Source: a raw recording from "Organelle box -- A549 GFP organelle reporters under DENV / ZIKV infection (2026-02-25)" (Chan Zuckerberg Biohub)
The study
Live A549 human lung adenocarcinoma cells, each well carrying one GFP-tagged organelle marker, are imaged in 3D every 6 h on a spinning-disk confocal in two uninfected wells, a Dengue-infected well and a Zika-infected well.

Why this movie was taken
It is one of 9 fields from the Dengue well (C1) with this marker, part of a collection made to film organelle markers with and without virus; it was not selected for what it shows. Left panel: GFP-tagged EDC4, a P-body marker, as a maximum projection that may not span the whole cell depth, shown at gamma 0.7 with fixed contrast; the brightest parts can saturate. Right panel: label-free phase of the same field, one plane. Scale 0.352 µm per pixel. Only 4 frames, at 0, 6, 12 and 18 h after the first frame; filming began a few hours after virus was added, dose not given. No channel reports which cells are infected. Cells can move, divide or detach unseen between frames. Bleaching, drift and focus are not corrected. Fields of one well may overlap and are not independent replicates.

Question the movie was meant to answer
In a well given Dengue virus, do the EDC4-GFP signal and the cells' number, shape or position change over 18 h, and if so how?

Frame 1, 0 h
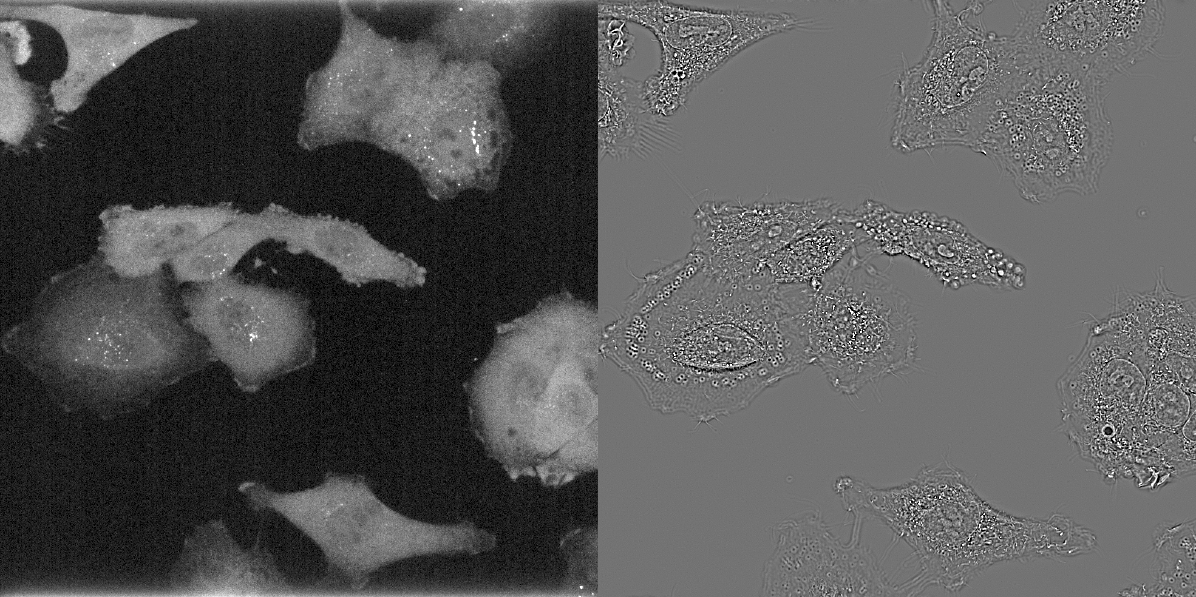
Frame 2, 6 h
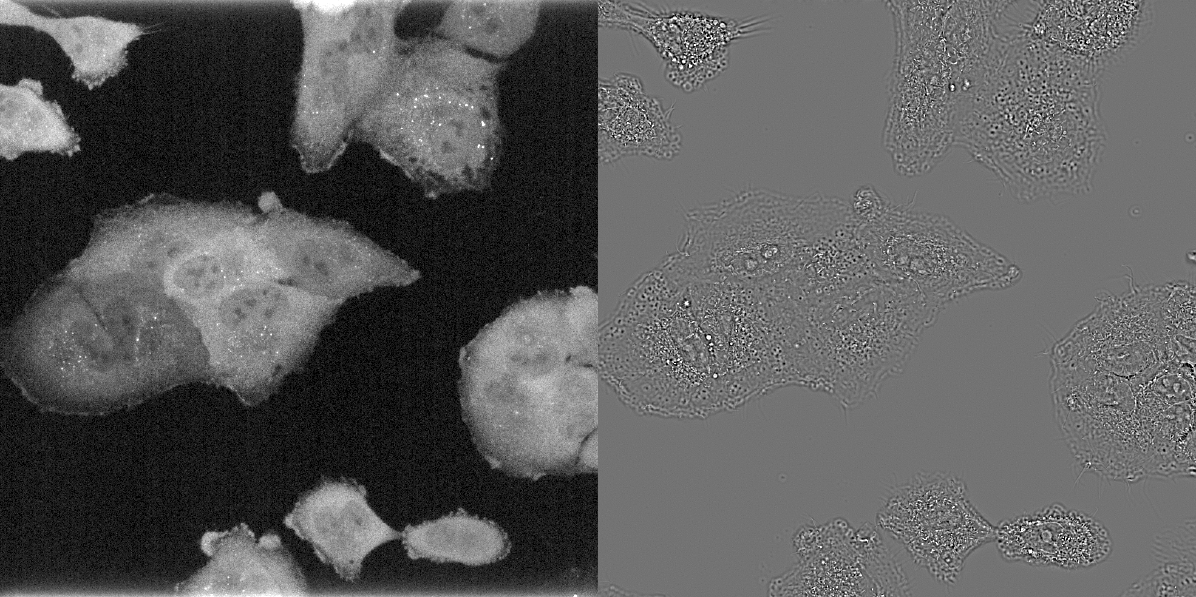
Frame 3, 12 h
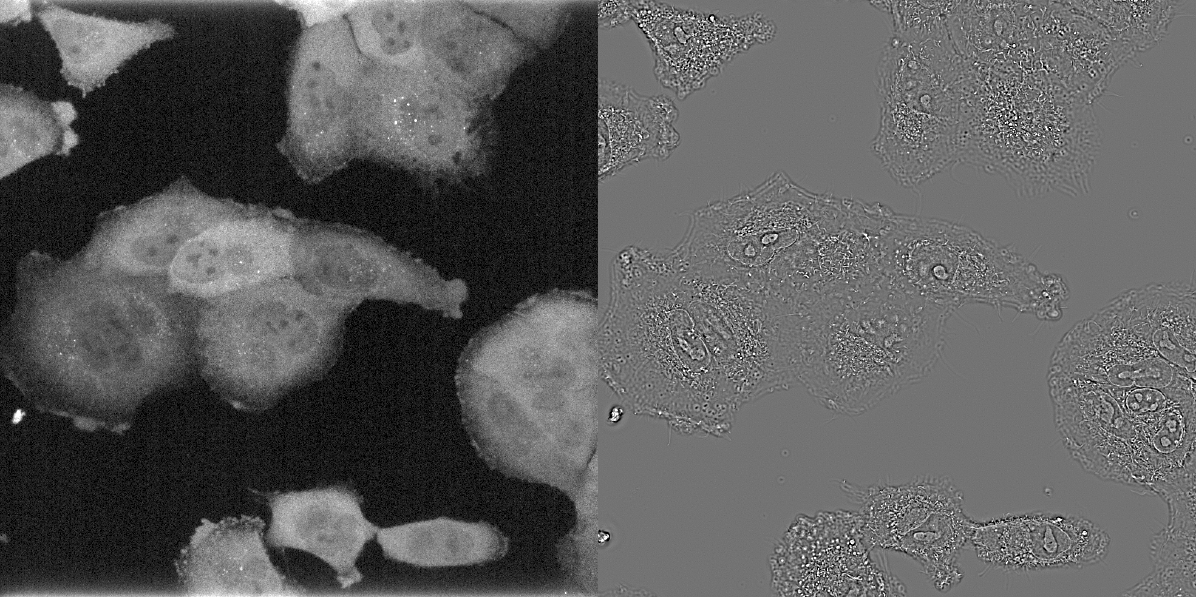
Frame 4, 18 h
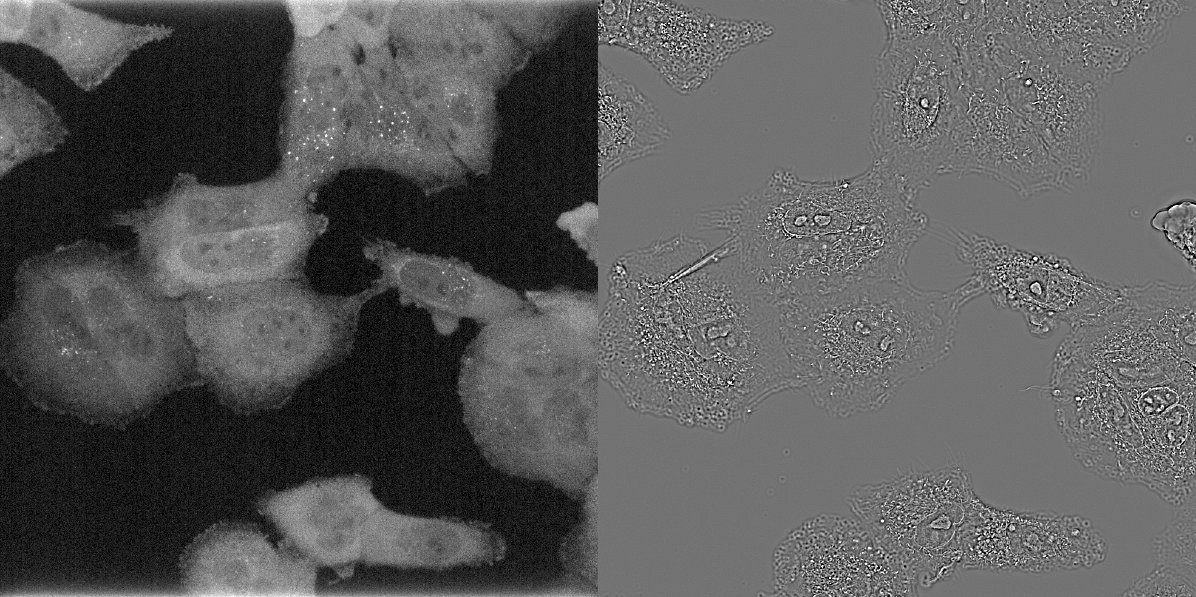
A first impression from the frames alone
Late EDC4 condensation in one cell, on the side where it has just joined another island. Seen: this cell had only weak foci at 12 h. At 18 h it holds many bright, well-separated puncta, densest beside and below the nucleus, toward the bridge to the old island. They are dispersed, unlike the tight juxtanuclear clumps at 0 h. The island cell across the bridge stays nearly free of puncta. Established: P-bodies grow when more repressed mRNA leaves translation. Inference: the rise may be a cell-autonomous switch (stress, cell cycle or infection), or may accompany the shape change and new contact. A well-wide change in medium or focus fits poorly because other cells stay diffuse. Uninfected fields lacked this rise, but so did another Dengue field.

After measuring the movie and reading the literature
One cell gains bright P-body-like dots late
Between two pictures six hours apart, one lung cell in a Dengue-treated well went from 3 to 20 bright EDC4 dots; the rise is in the images, but its cause (normal turnover, stress, virus or a shift in imaged depth) cannot be told from one unmarked cell.

EDC4 scaffolds P-bodies, small condensates of repressed mRNA and decay proteins. The first reader saw one cell in a Dengue-treated well acquire many dots between 12 and 18 h, as its island met another. What cannot be tested here comes first: there is no stack, infection marker, cell-cycle marker or second P-body protein, and there is one well per virus.

The gain is present in the pixels, in 1 cell. Strong foci number 5, 4, 3 and 20 at the four times (repeated). Two other cut-offs put the jump at 18 h too, negative peaks are almost absent, and shifting the outline leaves it. Median GFP fell 16% while the share of signal in foci rose from 0.03% to 0.76%. A smaller disc at the nucleus gives a milder 3 to 10. The cell across the bridge stayed at 2 then 3. Other cells are not all diffuse: the neighbour has foci throughout, owned the 0 h clump, and rose from 9 to 13.

Between 12 and 18 h, 0 of 21 matched uninfected cells gained more than 2 foci, and uninfected fields lose strong foci over the film. So the reader's remark that uninfected fields lacked this rise holds for that interval in two fields. It does not make the rise viral: 5 of 10 counted cells in this field had none, the other Dengue and Zika movies also lose foci overall, and none of them showed an equal gain in an ordinary spread cell.

The simplest account is normal turnover. Single uninfected cells change severalfold over 18 h, mostly downward, with one probable rise of 9 to 18 from 0 to 6 h. Live imaging elsewhere shows P-bodies rising through S phase, dissolving at mitosis and not inherited in number, though by less than seen here.

The projection could have produced the jump. Blurring the 18 h frame by 1.5 pixels hides 18 of 20 foci. Against this, the neighbour is sharp at 12 h, and mild blur would leave coarser bumps than observed; a blur of 2-3 pixels, or foci outside the imaged depth, remains possible.

A stress route through eIF2alpha would suit the timing in A549, but Dengue and West Nile are reported to reduce P-bodies. Contact is weakly supported: uninfected cells that join neighbours lose foci by eye, and the bridge side is also where this cell's cytoplasm lies.

Seen: an abrupt rise of EDC4 puncta in one cell within a projection. Untested: what the puncta are, whether they newly formed, and why. The deciding tests are the 12 h stack, per-cell counts over all 36 fields, and staining for DDX6 and Dengue NS3.

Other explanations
1. Depth or focus, about 25%. The maximum projection may not span the cell. For: blurring the 18 h frame by 1.5 px cuts 20 strong foci to 2, and this cell's fine texture at 12 h is weaker than its neighbour's (4.27 versus 5.38; partly because the neighbour has foci). Against: the touching neighbour has sharp foci at 12 h, and mild blur would leave coarse bumps: 99th percentile 16.6 after 1.5 px blur versus 11.9 observed at 12 h. But a 2-3 px blur gives 13.8-12.5, close to the observed value, so strong defocus or foci outside the depth are not excluded.
2. Dengue or stress response, about 17%. For: absent in 21 uninfected cells counted; eIF2alpha phosphorylation comes after 12 h and peaks at 24 h in infected A549; arsenite stress raises P-body number. Against: infection is unmarked, 1 well, 5 of 10 counted cells here stay at 0, and West Nile and Dengue are reported to reduce P-bodies.
3. New contact or shape change, about 5%. For: timing, side. Against: uninfected cells join neighbours while foci fall (by eye); the island partner does not gain; the foci lie where this cell's cytoplasm lies, so side is not independent evidence.
4. Identity swap or overlap with another cell, about 3%. Position and neighbours match at 12 and 18 h, but only four frames exist.
Noise, saturation, outline choice or display scaling do not account for the jump.

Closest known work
Nearest: PMC3534667 (opened, passages): live GFP-Dcp1a and anti-Hedls P-bodies in U2OS vary with the cell cycle, dissolve at mitosis, number not inherited. Same: appearance of P-bodies in single living cells. Differs: other cell line, smaller numbers, no virus. Left as new: only one larger, late, single-cell gain with EDC4-GFP in A549, cause unknown.
PMC4974515 (opened, passages): review, West Nile and Dengue reduce P-bodies; opposite direction.
PMC5309953 (opened, passages): A549 with Dengue, IRAV relocates from P-bodies to replication complexes; no live EDC4.
PMC10653888 (opened, passages): A549 with Dengue-4 or Zika, timing of eIF2alpha phosphorylation; no P-body passage found with my terms.
PMC3088712 (opened, passages): arsenite raises P-body number in U2OS.
PMC7370233 (opened, passages): other RNA viruses induce XRN1-DCP1/2 aggregates resembling P-bodies.

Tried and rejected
Relative-threshold whole-field counts were dominated by texture and did not separate wells; an absolute threshold on linearised intensity was used instead. Local-density discs flagged late hot spots in DENV_6 and DENV_7, but these were a retracting cell and a heavily speckled dim cell. The coarse-texture test for defocus was only partly decisive. Contact as cause was checked by eye in uninfected fields and not supported. A search linking P-bodies to contact or density found nothing.

